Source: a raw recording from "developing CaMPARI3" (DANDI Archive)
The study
CaMPARI is a fluorescent calcium sensor that violet light converts permanently from green to red while calcium is high. It also dims reversibly when it binds calcium (opposite sign to GCaMP). The authors expressed CaMPARI1 and candidate variants in mice with viral vectors and compared them by two-photon imaging of living visual cortex.

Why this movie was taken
It is one of many recordings made to compare variants. Mouse phpV8-3 (P60, sex unknown) received CaMPARI1 variant 8 by retro-orbital injection of a PHP.N-capsid virus. Imaging was at 950 nm, 100 µm deep by the recording's name, during visual stimulation of unstored type and timing. Left: fluorescence, fixed contrast. Right: same area, fall below each pixel's 85th percentile in this clip, in noise units, from 1 (black) to 10 (white); dimming appears white. The clip runs 0 to 59.6 s, 150 frames about 0.4 s apart, each averaging 12 raw frames, smoothed in time and space. It is a 172x172 px crop of a 512x512 field, enlarged 2-fold; scale not recorded. Crop and excerpt were placed using the authors' traces, so are not a random sample. Motion and bleaching are uncorrected; noise, tissue movement, stray light or vessel shadows can also show. The picture may be rotated or mirrored.

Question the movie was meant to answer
Does the sensor's fluorescence change during the recording, and if so where, when and for how long?

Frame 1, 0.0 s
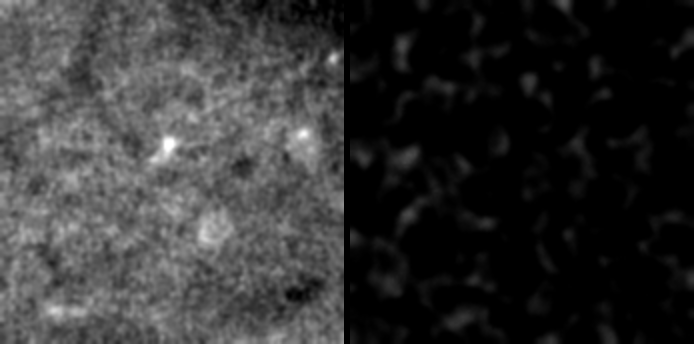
Upper-layer visual cortex of a living mouse is at or near its low-calcium baseline as the clip begins, with no cell clearly dimmed. The tissue at 100 µm is probably the layer 1 to layer 2 border, where neuron bodies sit in neuropil, a dense felt of dendrites and axons. CaMPARI1 variant 8, delivered through the blood by a PHP.N-capsid virus, fills this felt as a grainy glow. One rounded cell body stands out below the centre, and a few compact, brighter structures could be small somata, processes or sensor aggregates. The dark gaps are probably vessels or cells without sensor.

When visual input makes a neuron fire, voltage-gated channels let calcium in; it binds the sensor's calmodulin, and the chromophore environment shifts so that fluorescence falls. Pumps and exchangers then clear the calcium and the light returns. The recording tests this reversible dimming, not the permanent violet-driven conversion, so activity should appear as a cell-shaped fall.

The dimming map now holds only faint, scattered wisps, with none clearly matching the rounded soma, which fits noise better than spiking. Because the reference is each pixel's own high level in this clip, a start near it fits quiet cells, but uncorrected bleaching would also make early frames brightest.

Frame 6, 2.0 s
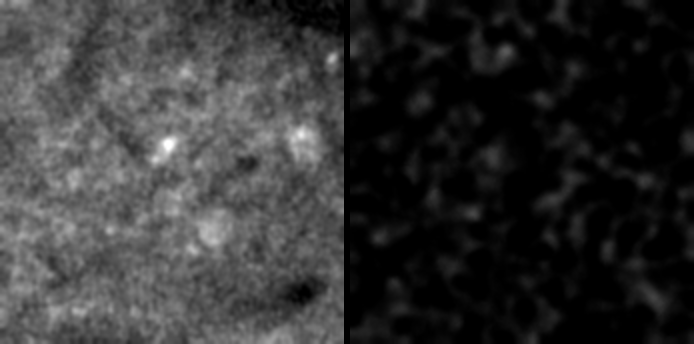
The tissue as a whole dims by about 1% over these two seconds, and no neuron yet shows a convincing calcium response of its own. The dimming map fills with a faint mesh that follows no cell outline. Many dendrites and axons taking up a little calcium together could do this, but so could a change in laser power or in stray light from the visual display. The rounded soma below the centre stays bright to 1.2 s and then begins to fall, with a thin, partial patch along its edge by 2.0 s. The body near the right edge does not dim below its starting level. A burst of spikes should dim one cell coherently against its surroundings and then let it recover as calcium is cleared; sparse spikes or weak dendritic input could fall below this sensor's detection limit.

The tissue holds still in the plane, so the small changes in the dark track beside the brightest compact structure, in the dark gap at lower right and in the elongated bright structure at lower left are no larger than photon noise produces elsewhere. The narrow dark track is perhaps a capillary. The right-hand structure looks like a soma containing a bright spot, possibly aggregated sensor.

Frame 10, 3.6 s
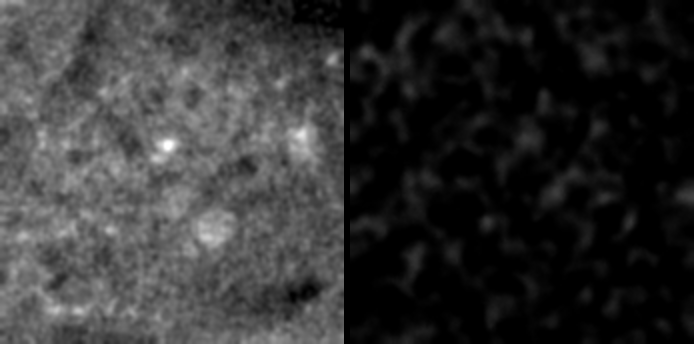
The rounded soma dims briefly, together with the tissue around it. From 2.0 s a patch spreads across it in the dimming map, fills about 80% of its outline at 2.4 to 2.8 s and is mostly gone by 3.2 to 3.6 s, as the cell regains its brightness. The soma loses about 4% of its counts from its level at 1.2 s, partly shared with the field-wide fall, which bottoms at 2.4 s. The shape and reversal are what a small somatic calcium rise would give. Relative to its surroundings, however, the fall is only about as deep as chance produces for a soma-sized area, so it is a weak candidate rather than a response.

A separate faint patch just above this soma persists through these frames. It could be local dendritic or axonal calcium, but it has no cell shape and the whole neuropil is dim at the same time. The right-hand soma shows no such fall.

The elongated structure at lower left looks stronger again, which argues against bleaching as the cause of its earlier weakness; photon noise is enough to explain both. The small rounded dark spots in the neuropil are probably unlabelled cell bodies or small vessels in cross-section.

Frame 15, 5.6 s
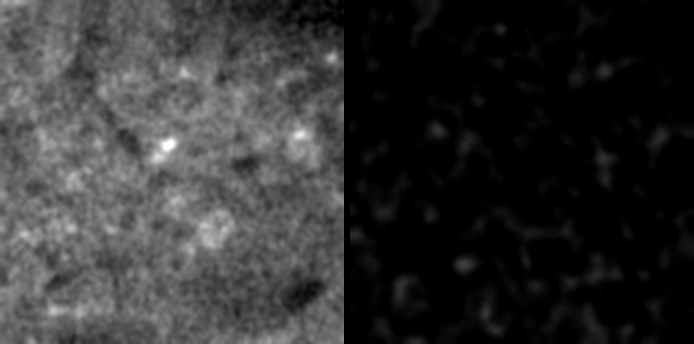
The tissue brightens back from its first broad dimming, and the dimming map empties. The field stays dim until about 4.4 s and recovers within a second, so whatever lowered the light was reversible, which bleaching is not. Calcium clearance across many fine processes would look like this, but the recovery is shared by the whole field, as a change in laser power or display light would be. The weak patch that persisted above the rounded soma has gone.

Neither soma shows a convincing calcium response. The rounded soma has returned to its earlier brightness by about 4 s, with no cell-shaped fall at 5.6 s. It looks mottled now, with a duller interior, but a patch this small and brief is within the photon noise, so it does not show whether the sensor is sparser in the nucleus. The faint thread reaching its edge is too weak to call an active dendrite.

The dark track beside the brightest structure and the lower-right gap keep their place and depth, which fits stable vessels in a still focal plane.

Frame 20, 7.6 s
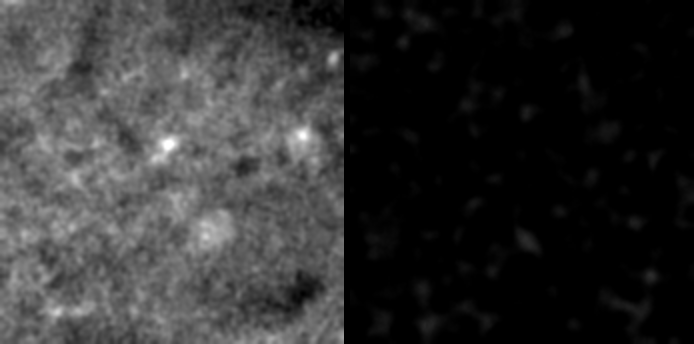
The tissue reaches its first bright peak at about 7.2 s, with the dimming map almost empty, and the neurons show no resolvable calcium response. The rounded soma stays bright and its duller interior fills in within about a second, without a cell-shaped fall. So quick a reversal is what photon noise in a small area would give, and there is no need to suppose that the nucleus moved through the focal plane. The right-hand soma also remains bright.

A faint, slanted patch lies at the edge of the rounded soma at 7.6 s, mostly outside the cell body. A small dendritic calcium rise is possible, but the patch is close to the background flicker, as is the loss of contrast in the small bright bump beside it.

The lower-right gap keeps its contrast with the labelled neuropil around it. If it is a vessel, it shows no measurable change in width or position here.

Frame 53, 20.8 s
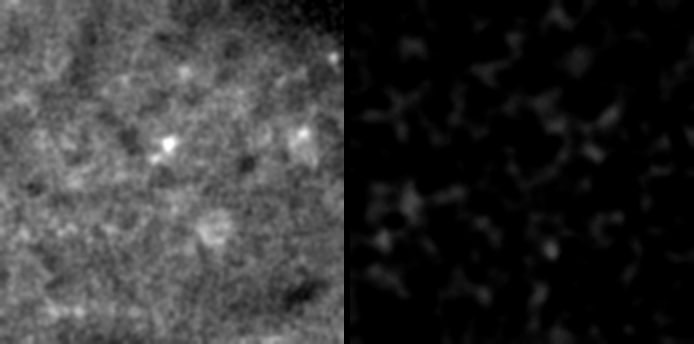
The tissue goes through two broad dimmings, each of about 1%, with a bright interval between them. The mesh in the dimming map builds from about 10.5 s, is densest around 12 s and clears by 13.6 s; it refills from about 15 s, stays dense from 17 to 20 s and thins by 20.8 s. Together with the dip at about 2.4 s this makes three reversible falls. Many dendrites and axons taking up a little calcium during visual input could do this, but so could laser power or light from the display, because the mesh ignores cell outlines. Bleaching cannot explain repeated returns.

Neither soma shows a convincing response. The rounded soma carries a faint, soma-shaped patch at 13.6 to 14.0 s, when the field is otherwise bright, and recovers afterwards. Like its fall at 2.4 to 2.8 s, this is no deeper than chance gives for an area of that size. At 20.8 s the brighter dimming spot lies at its lower edge, not across it.

In the left-hand neuropil, a compact bright structure has begun to dim by 20.4 s. The small dark spot nearby, probably an unlabelled cell or small vessel, has been present throughout.

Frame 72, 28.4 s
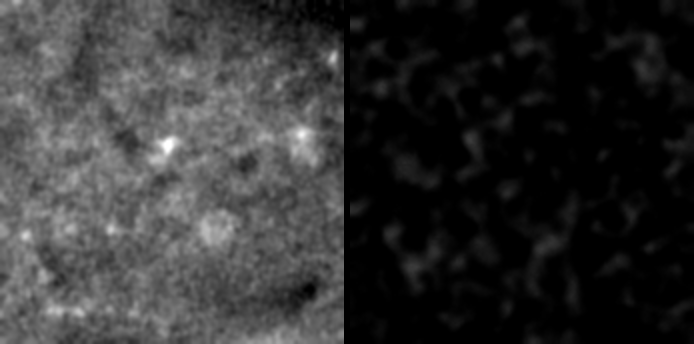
The tissue brightens back to its reference level by 22 s and then dims again by about 1%, from 24.4 s until it begins to recover at 28.4 s. This is the fourth broad, reversible fall. Neither soma shows a resolvable calcium response. Shared synaptic or arousal-related calcium could produce such swings, but the mesh ignores cell outlines, so laser power or display light remain as likely.

The clearest local change is in the far-left neuropil. A compact bright structure there, only a few micrometres across if the field is as large as in a related CaMPARI study (PMC9871923), stays dimmer than the surrounding tissue from about 20 s to 26 s and recovers by 27.6 s. Few other places in the tissue hold so deep a fall for three seconds, so it is probably more than photon noise. Sustained calcium in a dendrite or axon and then clearance would look like this. A small local shift of the structure in depth would look the same, although the tissue as a whole shows no sideways movement.

The small bump beside the rounded soma looks strong around 23 to 25 s and faint at 28.4 s, a change within its ordinary flicker.

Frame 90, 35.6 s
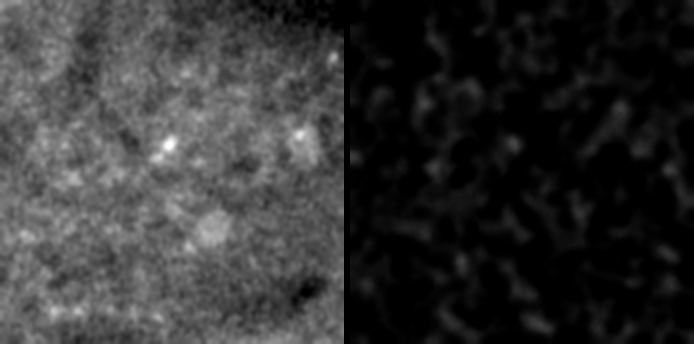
A soma-sized patch of neuropil beside the right-hand soma dims, the strongest local fall so far. It starts at about 32.4 s, is deepest at 34.0 s and is gone relative to its surroundings by 35.6 s, staying below half depth for about 2 s. At its deepest it has lost about 4% of its counts beyond the loss in the tissue around it. Calcium entering and leaving a group of dendrites or axons, or a dim cell body not resolved from the neuropil, could do this. It remains a cautious candidate, because chance brightenings of almost this size also occur. The right-hand soma itself stays bright.

The same seconds bring a fifth broad dimming. The tissue is near its reference level from 28.8 to 31 s, falls by about 1.4% to a trough at 33.6 to 34.0 s and has only half recovered at 35.6 s. Repeated visual drive could pace these falls, as could laser power, display light or slow vessel oscillations, which occur spontaneously near 0.1 Hz (PMC11023696).

The rounded soma carries partial, faint patches at 34 s, without whole-cell dimming beyond the field's. The brightest compact structure and the bump beside the rounded soma keep their places.

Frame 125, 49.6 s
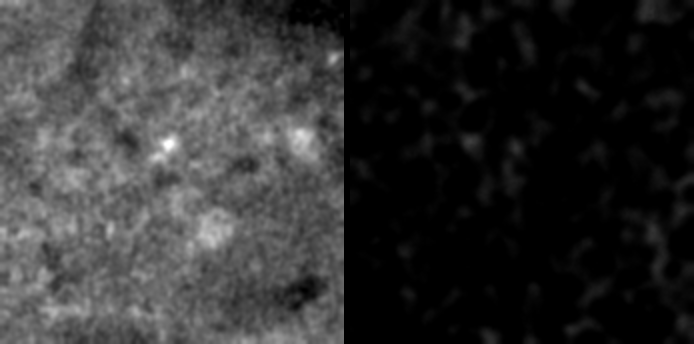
The tissue dims broadly a sixth time and then brightens to its highest level of the clip so far, while neither soma shows a resolvable calcium response. The field falls by about 1.5% to a trough at 42.0 to 42.4 s, recovers by 45 s, peaks at about 47 s and starts to dim again by 49.6 s. The falls now fit a cycle of about 8 s. A related study of this sensor showed mice 4 s of drifting grating followed by 4 s (or 8 s) of gray screen (PMC9871923), so the stimulus is a likely pacemaker, though its times are not stored here. Pacing does not prove calcium: the swing is about as large in sparsely labelled tissue as in bright, sensor-filled structures, which suits display light or diffuse out-of-focus fluorescence better than dimming inside labelled cells. Spontaneous vessel oscillations near 0.1 Hz (PMC11023696) are a weaker alternative. The late return argues against substantial net bleaching.

The patch beside the right-hand soma dims again slightly at 41.6 to 42.4 s, but with less than half its depth at 34 s and within chance. At 44.0 to 44.8 s, weak scattered patches remain, with no dominant one. The rounded soma looks mottled, within its usual noise.

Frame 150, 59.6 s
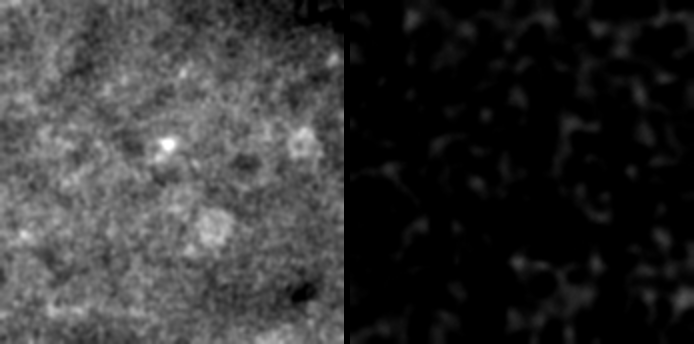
The broad swings continue more weakly as the clip ends, and neither soma shows a resolvable calcium response. The field dips by about 0.8 to 1.2% to troughs at 52.0 s and 57.2 s, is bright at about 53.6 and 56.0 s, and is partly recovered at 59.6 s. Both main troughs still fall close to the dim half of the 8 s cycle, so the cycle persists with smaller amplitude rather than breaking down. A weakening neural response to a repeated stimulus is possible, but so is any uniform light change paced by the display.

The right-hand soma appears as a body with a bright spot that fades somewhat but remains to the end. A small duller hole beside the spot, hinted at 56.8 s and clearer at 59.6 s, is no stronger than the noise seen in this cell at other times, so it does not establish that the nucleus has come into focus. The rounded soma keeps its brightness, and the small bump beside it is visible.

Across the clip, then, the sensor reports no convincing cell-wide activity. The rounded soma's brief, soma-shaped fall at 2.4 to 2.8 s and the neuropil patch at 34 s are the candidates; sparse spikes or weak dendritic calcium could have gone undetected.

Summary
CaMPARI1 variant 8 binds the calcium that enters active neurons and dims, then brightens as pumps and exchangers clear it. A spiking cell should therefore appear as a cell-shaped fall. In this patch of visual cortex the whole tissue instead goes through weak, reversible dimmings of about 1 to 1.5%, with troughs near 2.4, 12, 17 to 20, 25 to 28, 34, 42, 52 and 57 s. They begin at the start of the clip and follow a cycle of about 8 s.

Local changes are smaller. The rounded soma dims over most of its outline at 2.4 to 2.8 s and recovers by 4 s, but no deeper against its surroundings than chance allows. A soma-sized patch of neuropil beside the right-hand soma dims from about 32.4 to 35.6 s, the strongest local fall. Its dimming at about 42 s is within chance. The tissue does not drift sideways measurably, and most small appearances and disappearances are photon noise. The final 10 s are as bright as the first, so there is little net bleaching.

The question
Partly. Fluorescence does change, but the movie does not establish that calcium causes it. The broad swings last a few seconds each and ignore cell outlines. The best local event is the patch beside the right-hand soma: about 4% of its counts beyond the surrounding fall, deepest at 34.0 s, below half depth for about 2 s. In earlier work the median visual response of CaMPARI1 neurons was about a 10% fall (PMC9871923); a somatic response that large would probably have shown here, and neither soma gives one. Another mouse with the same variant shows what a clear case looks like: one cell body darkens as a whole and stays dark. Sparse spikes could have been missed, and stimulus times are not stored.

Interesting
1. The 8 s cycle fits the stimulus. A related study used 4 s of grating and 4 s of gray in 40 trials (PMC9871923), and this recording's full length, about 321 s, would hold 40 trials of 8 s. Another recording from the same mouse swings with the same period and phase relative to its start. I am fairly confident the swings are paced by the trials, but not that they are calcium: here they are about as large in sparsely labelled tissue as in bright structures, which favours display light or diffuse fluorescence. Repeating the stimulus with the laser off, or with a calcium-insensitive label, would decide it.

2. The patch beside the right-hand soma could be dendrites or axons, or a dim cell, taking up calcium together. Its fall coincides with a broad swing, and chance brightenings come close in size. Confidence is low. Averaging this place over all repeats of each grating direction would test it.

3. A compact bright structure in the far-left neuropil stays dim from about 20 to 26 s, longer than noise usually lasts, and recovers by 27.6 s. It may be a process with sustained calcium or one that shifted slightly in depth. Confidence is low. Imaging several depths at once, with a second label, would separate these.

